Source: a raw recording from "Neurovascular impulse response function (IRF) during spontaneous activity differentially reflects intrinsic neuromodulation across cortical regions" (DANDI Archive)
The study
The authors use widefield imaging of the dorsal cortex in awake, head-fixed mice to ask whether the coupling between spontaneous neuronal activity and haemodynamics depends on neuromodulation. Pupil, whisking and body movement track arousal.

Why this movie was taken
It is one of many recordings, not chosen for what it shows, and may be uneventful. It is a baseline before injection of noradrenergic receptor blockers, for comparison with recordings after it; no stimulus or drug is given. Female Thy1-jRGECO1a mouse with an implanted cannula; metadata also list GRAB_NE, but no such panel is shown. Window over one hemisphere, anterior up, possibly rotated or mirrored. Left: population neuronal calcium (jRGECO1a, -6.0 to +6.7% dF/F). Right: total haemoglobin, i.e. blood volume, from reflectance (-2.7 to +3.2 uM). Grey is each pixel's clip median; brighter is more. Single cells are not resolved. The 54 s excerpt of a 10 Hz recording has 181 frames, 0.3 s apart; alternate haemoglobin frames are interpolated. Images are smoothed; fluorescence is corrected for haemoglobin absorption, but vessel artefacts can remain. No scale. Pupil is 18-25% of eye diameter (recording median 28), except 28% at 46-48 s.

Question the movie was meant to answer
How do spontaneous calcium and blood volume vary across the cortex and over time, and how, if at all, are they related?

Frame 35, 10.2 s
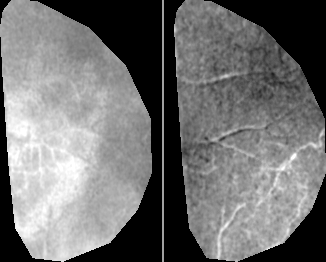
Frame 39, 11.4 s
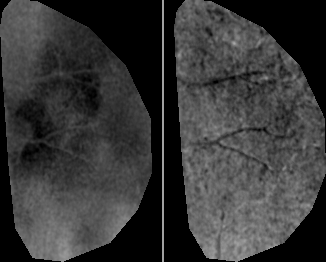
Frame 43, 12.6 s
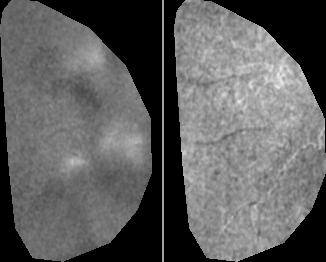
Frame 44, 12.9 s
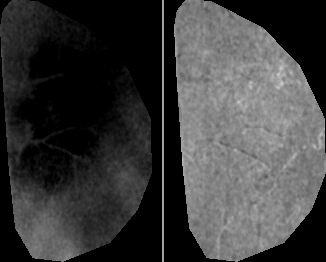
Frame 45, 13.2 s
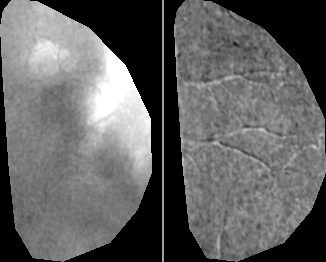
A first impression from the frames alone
One cortical module repeatedly switches off by itself. Seen: neurons in nearly the same patch fall below their median while neighbours stay near median or active at 9.0, 11.4, 12.3-12.6, 13.8, 38.4, 41.4 and 48.6 s. The patch fires at other times (26.1, 30.6, 39.3-39.9 s), so it is not dead or shaded tissue. The notes describe several of these events singly, not as one recurring site. Inference: a cortical module, perhaps limb or orofacial sensorimotor cortex, has a local off state driven by inhibition, adaptation or loss of thalamic drive, separate from the hemisphere-wide silences. Local off periods are known from other work, mainly in sleep or drowsiness.

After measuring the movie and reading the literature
One cortical patch repeatedly dips and rises locally
In one awake mouse a patch of cortex repeatedly dips below its usual calcium level apart from its surroundings, but it also rises apart from them, and these recordings cannot tell a special "off" state from strong two-way fluctuation.

No test available here can show that neurons fall silent: there are no spikes, no EEG and no calcium-insensitive fluorescence. What can be checked is whether the patch dips, where, and more than its own variability would give.

It does dip. In seven of the eight listed frames checked, a small core lies more than 1% dF/F below its surroundings. The clearest is 9.0 s, when the patch is -2.6% and the hemisphere median +0.1%. But only two of the eight have a hemisphere near its median, and 11.4 s is a widespread dip. The patch straddles the anterior vessel. Its lateral edge sits near x=95-98 in six of seven dips and in a similar place in bright frames, which suggests a functional border. Blood signal is a poor explanation: the haemoglobin map at dips does not resemble the calcium map (r = 0.02), and calcium leads blood volume.

The site is special mainly in being lively. It is in the top 1% for local dips, top 9% for local highs and top 2% for variance. In this clip 30 dips and 22 rises fit surrogate data (p = 0.19); the distribution has one peak, and the patch's most extreme departures from the hemisphere are upward. That favours two-way fluctuation of a module, with dips its lower range.

The evidence is not one-sided. In the other baseline clip of this mouse the same place has 55 dips and 22 rises, an asymmetry that survives correction for 225 sites (p = 0.01), though it disappears if zero is redefined. And the surrogate tests recover added off events in at most 27% of runs, so the lack of excess in the main clip proves little. Under noradrenergic blockade the same site has no local dips and 11 rises. Drowsy local sleep would not simply predict that, but drug and arousal change together in one clip.

I therefore rate a module with strong two-way fluctuation at about 70% and a true local off state at about 20%. Inhibition, adaptation and loss of thalamic drive are untested. The claim covers one mouse: two baseline clips show the site, one blockade clip lacks it, and three clips of two other mice cannot be area-matched.

The paper could not be found and the record says nothing of this. Locally restricted slow waves in resting wakefulness are already described (PMC5401891), so only the particular recurring site is new. The full 10 Hz recording, atlas alignment and unit recordings there would decide it.

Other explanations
1. True local neuronal off state, about 20%. For: same place in 2 of 2 baseline clips of this mouse (low maps r = 0.98, selected with the same mask); dip excess in movie 27. Against: no dip excess or negative skew in this clip, with weak power; patch skew-R is positive (+0.68, surrogate limit 0.34), meaning the extreme excursions are upward; no dips in the blockade clip despite very small pupils, drug and arousal confounded.
2. Post-burst undershoot as main cause, about 5%. Frame before a dip is +0.37 (SEM 0.18), earlier frames are not raised, recovery is immediate. Faster alternation cannot be seen at 0.3 s.
3. Blood absorption or motion, about 3%. Haemoglobin residual at dips -0.06 uM, SD 0.27; Ca and Hb low maps r = 0.02; Ca leads Hb, r 0.41 at 1.8 s. Leading Hb components versus core |r| <= 0.18. Thin vessel edge ghosts exist.
4. Baseline choice, about 2% as the whole cause: zero is each pixel's clip median, and the movie 27 asymmetry depends on where zero is set.
A posterior-bright/anterior-dark pattern at 9.0 s (frame 30) would be part of explanation 1 or the best one.

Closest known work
Nearest opened: PMC5401891 (passages). Its Introduction says slow waves occur in resting wakefulness and may be locally restricted, neighbours being in another state. Its own data are voltage imaging from anaesthesia toward waking. Left as new here: only a particular recurring site in one mouse.
PMC5648115 (passages opened): awake Thy1-GCaMP6 widefield, more focal motor and somatosensory structure at 0.4-4 Hz than under anaesthesia; correlations, not dips.
PMC5328594 (passages opened): awake and anaesthetised motifs; thalamic spikes predict and report cycles of cortical inhibition and excitation; spike-triggered averages.
PMC4686423 (passages opened): thalamic reticular drive induces local slow waves and OFF periods in awake mice; cites spontaneous local sleep.
PMC12632314 (passages opened): induces local ON/OFF in wake; cites spontaneous local sleep in rodents after extended wakefulness.
PMC9722264 (passages opened): slow-wave versus persistent states, the former under isoflurane.
PMC11177117 (passages opened): a similar four-channel system with jRGECO1a; no local dips in the passages read.
PMC6596702 and PMC3928052, cited there, could not be opened; relevance by title only.

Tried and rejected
- Dip excess in the main clip: none by three surrogate tests. Positive controls failed, so these are uninformative rather than negative.
- "Nearly as many rises as dips" as a general statement: dropped. It holds in the main clip (30/22) but not in movie 27 (55/22); the closer counts in a check were re-zeroed.
- Core "self-low with hemisphere near zero" excess in movie 27 (38 vs 17): real hemisphere traces may sit near zero more often than Gaussian surrogates, so less weight.
- Rhythm: residual autocorrelation 0.26 at 0.3 s, near zero by 0.9 s.
- Behaviour: 27 two-second bins, |rho| < 0.17, p > 0.45 for low fraction; cannot exclude fast whisker links.
- Projection, averaging, excerpting: there is no projection across depth in the display, but one-photon signal mixes depths; smoothing blurs rather than creates a fixed edge; keeping every third frame can alias and shorten dips; clip-median subtraction defines what counts as a dip and could produce the asymmetry in movie 27. A 54 s excerpt cannot give long-term frequency. Frame 44 is clipped black across the patch.
- Failed runs: 8 (partial), 18, 19, 28.
- Not done: atlas and image registration (same-mouse clips overlaid by frame coordinates), full recording.

